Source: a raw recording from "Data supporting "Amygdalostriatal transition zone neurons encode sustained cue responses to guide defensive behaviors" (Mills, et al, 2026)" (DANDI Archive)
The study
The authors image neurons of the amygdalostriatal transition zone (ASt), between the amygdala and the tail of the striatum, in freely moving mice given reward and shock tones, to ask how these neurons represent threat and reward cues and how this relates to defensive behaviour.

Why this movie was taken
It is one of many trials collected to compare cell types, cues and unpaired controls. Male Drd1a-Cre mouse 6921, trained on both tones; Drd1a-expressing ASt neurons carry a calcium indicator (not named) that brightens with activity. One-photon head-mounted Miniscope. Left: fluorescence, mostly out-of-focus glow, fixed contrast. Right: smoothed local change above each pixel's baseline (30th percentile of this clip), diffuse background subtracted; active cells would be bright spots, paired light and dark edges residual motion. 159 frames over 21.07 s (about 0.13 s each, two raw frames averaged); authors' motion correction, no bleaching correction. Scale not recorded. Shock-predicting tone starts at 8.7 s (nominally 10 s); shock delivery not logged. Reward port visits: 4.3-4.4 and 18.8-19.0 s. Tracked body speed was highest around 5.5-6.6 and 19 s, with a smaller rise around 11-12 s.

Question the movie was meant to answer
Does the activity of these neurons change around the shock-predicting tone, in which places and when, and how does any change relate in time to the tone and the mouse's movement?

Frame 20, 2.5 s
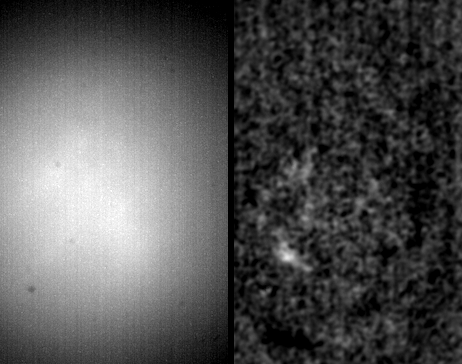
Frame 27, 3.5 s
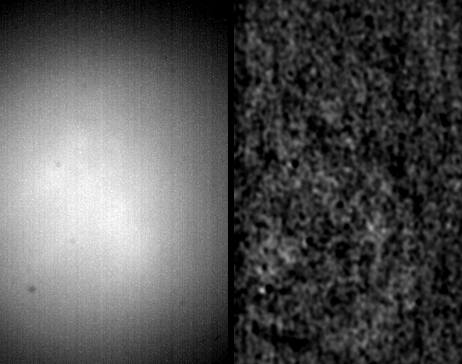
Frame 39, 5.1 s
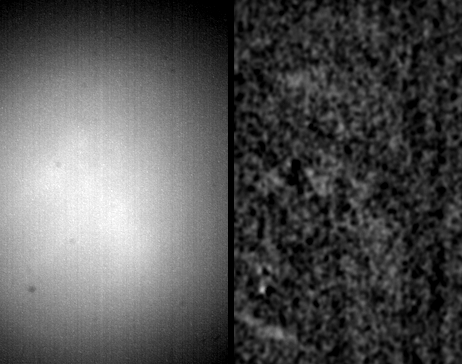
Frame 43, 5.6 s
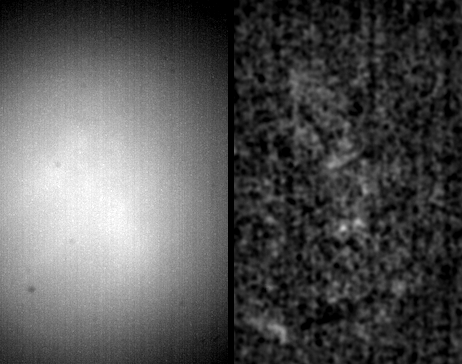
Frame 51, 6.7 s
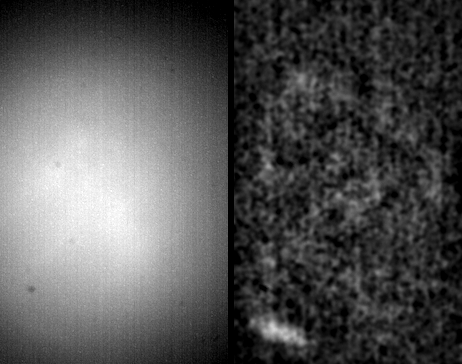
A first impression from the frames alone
The tone-recruited site is the same place that was darker than baseline before the tone. Seen: the compact dark patch at about 0.5-2.4 s, again at 4.1 s and at 7.6-7.7 s, coincides within about a pixel or two with the spot that brightens at 10.8-12.5 s and 19.7-21.1 s. At 7.6-7.7 s the dark area is two-lobed, like the later soma plus extension. The notes treat the dark patch as a neighbour of the cell or as a fixed structure, and never as the cell itself. Established: the map shows change from each pixel's 30th percentile over this clip, so a cell with standing fluorescence that falls below that level looks dark. Inference: the site may change in both directions, with ongoing activity that drops while the mouse is still, near the port visit and about 1 s before the tone, then rises during the tone. That would be unusual for a striatal-type neuron expected to be nearly silent. Axial movement of a statically bright cell, or a vessel overhead, is a serious alternative. The percentile baseline also makes early quiet periods look dark if the cell is bright for much of the clip.

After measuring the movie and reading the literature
A cell-like spot dims before it later brightens
In one recording, a cell-like spot that brightens during a shock-warning tone was slightly dimmer in the first two seconds than at later quiet times, but its cause, whether reduced activity, the cell's true rest or small tissue and focus changes, could not be tested.

The tests that would settle this could not be run: a session-wide baseline, the same cell in its other 30 trials, and a reference for axial movement. What follows concerns one cell-like site in one trial.

The first reader named three dark episodes at a site that later brightens in the shock tone. Two of three hold. At 0.5-2.4 s the site is 0.18 raw units below its reference, lower than all 354 displaced masks. Its centroid is 1.5 px from the bright phase, although its darkest pixel is 7 px away, and the maps correlate at 0.79. At 4.0-4.4 s a weaker drop is matched by 1 of 354 masks and its centroid is shifted by 6 px. At 7.6-7.7 s the soma is not dark: 123 of 354 masks are as low. The supposed dip one second before the tone is dropped.

The object stays brighter than its surround during the dip, and the dip has the same radial profile as the later brightening. So it is seen as a loss of standing light in one footprint. Why is untested.

Stillness does not explain it. At 17.6-18.3 s the mouse was as still and the glow lower, without a dip, and the 4.1 s drop came while the mouse was moving slowly. The second port visit gives a drop that depends on the background used.

An optical cause stays open. A second site of nine dims too, recovery coincides with a field-wide rise in glow, and static contrast rises just afterwards. A modest blur would give the right depth. Against it, contrast was lower still at 16-18 s without a dip, and sideways shift is far too small.

Processing matters. The 30th percentile of one 21 s excerpt sets the zero, so calling the phase 'below baseline' depends on the excerpt: true rest would look dark if later activity were slightly raised. Two-frame averaging, the 25 px background and contrast clipping change apparent depth but cannot by themselves make a drop that is also seen in the intensity panel. The authors' rigid correction leaves axial motion untouched.

I put near-true rest at about half, movement or focus at 30%, a suspension of ongoing activity at about one in ten. 'Tone-recruited' is also unproven: a strict threshold is crossed at 10.9 s, 2.2 s after tone onset and near a rise in body speed.

In other mice, 7 of 67 active sites dip comparably, in four of five movies including the unpaired control. Negatively modulated striatal neurons are known (PMC11057506), and the source paper reports Drd1a-rich clusters inhibited by the tone. Little is left as new.

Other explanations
(1) Residual axial or local tissue movement of a standing bright cell (about 30%). For: second site dark at once; recovery with a field-wide glow jump; 4.1 s dip has bright arcs in the field and a shifted centroid; blurring the base image by 4-8 px gives -0.10 to -0.26 at the cell; static contrast was lower in the dip (0.995-0.998) than just after it (1.020) and at 4.5-6.3 s (1.007); the blur proxy was higher in the dip (0.11-0.18) than at 8-9.7 s (-0.12). Against: static contrast was lower still (0.986) and the blur proxy equal (0.16) at 16-18 s, and the proxy was highest (0.35) at 2.7-3.9 s, with no dip at either time; tissue shift 0.06 px or less, and a 3 px shift changes the cell by at most -0.07; movement, blur proxy and glow explain 15% of quiet variance, leaving -0.17. The profile test is weak against defocus, because simulated blur gave no clean bright ring.
(2) A true drop of ongoing activity below the ordinary level (about 12%). For: two drops with cell-like shape. Against: not set by stillness (17.6-18.3 s; the 4.1 s dip came while speed averaged 33 px/s); second port visit unclear (-0.12 with rings, -0.04 quadratic); soma not dark 1 s before the tone.
(3) Switch-on effect at trial start (scope off between trials; clip near a trial start is inferred). Would have to be local to few sites; about 5%.
(4) Vessel or haemodynamic shadow, under 5%: the dip has the later bright footprint.
(5) Percentile plus white noise: excluded for (a) by checks.

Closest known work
Nearest opened: PMC11057506 (passages): one-photon endoscopy of striatal hyperpolarized-at-rest neurons in freely moving mice, with negatively modulated neurons (calcium events cease) around movement or cues. Same: downward change in striatal cells. Differs: dorsal striatum, many events; here one site, one or two unexplained dips in ASt. 
PMC13592531 (passages): same dataset, Drd1a ASt cells; trial-averaged inhibition by the shock tone, not a dip before a rise. 
PMC5786099 (passages): dorsomedial striatum, Pavlovian task; neurons activated on unrewarded and inhibited on rewarded trials, a higher share of them dSPNs. 
PMC9897731 (passages): D1R tail-striatum neurons respond to movement onset and some to the tone; fits the rise. 
PMC7318612 (not opened; abstract): z-motion artefacts in awake imaging. 
Left as new: only that one ASt site shows a dim phase before a bright one in one trial, with cause unknown.

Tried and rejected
Depth from the change panel (clips at -0.1). Percentile plus white noise. Rigid shift: dust and tissue registration. Scaling with glow: glow rose about 3.5 units at 18.5 s without a rise at the cell, and was lower at 17.6-18.3 s without a dip. Dip whenever still. Dip 1 s before the tone at the soma. Global focus loss: not decided; the indices disagree between epochs.

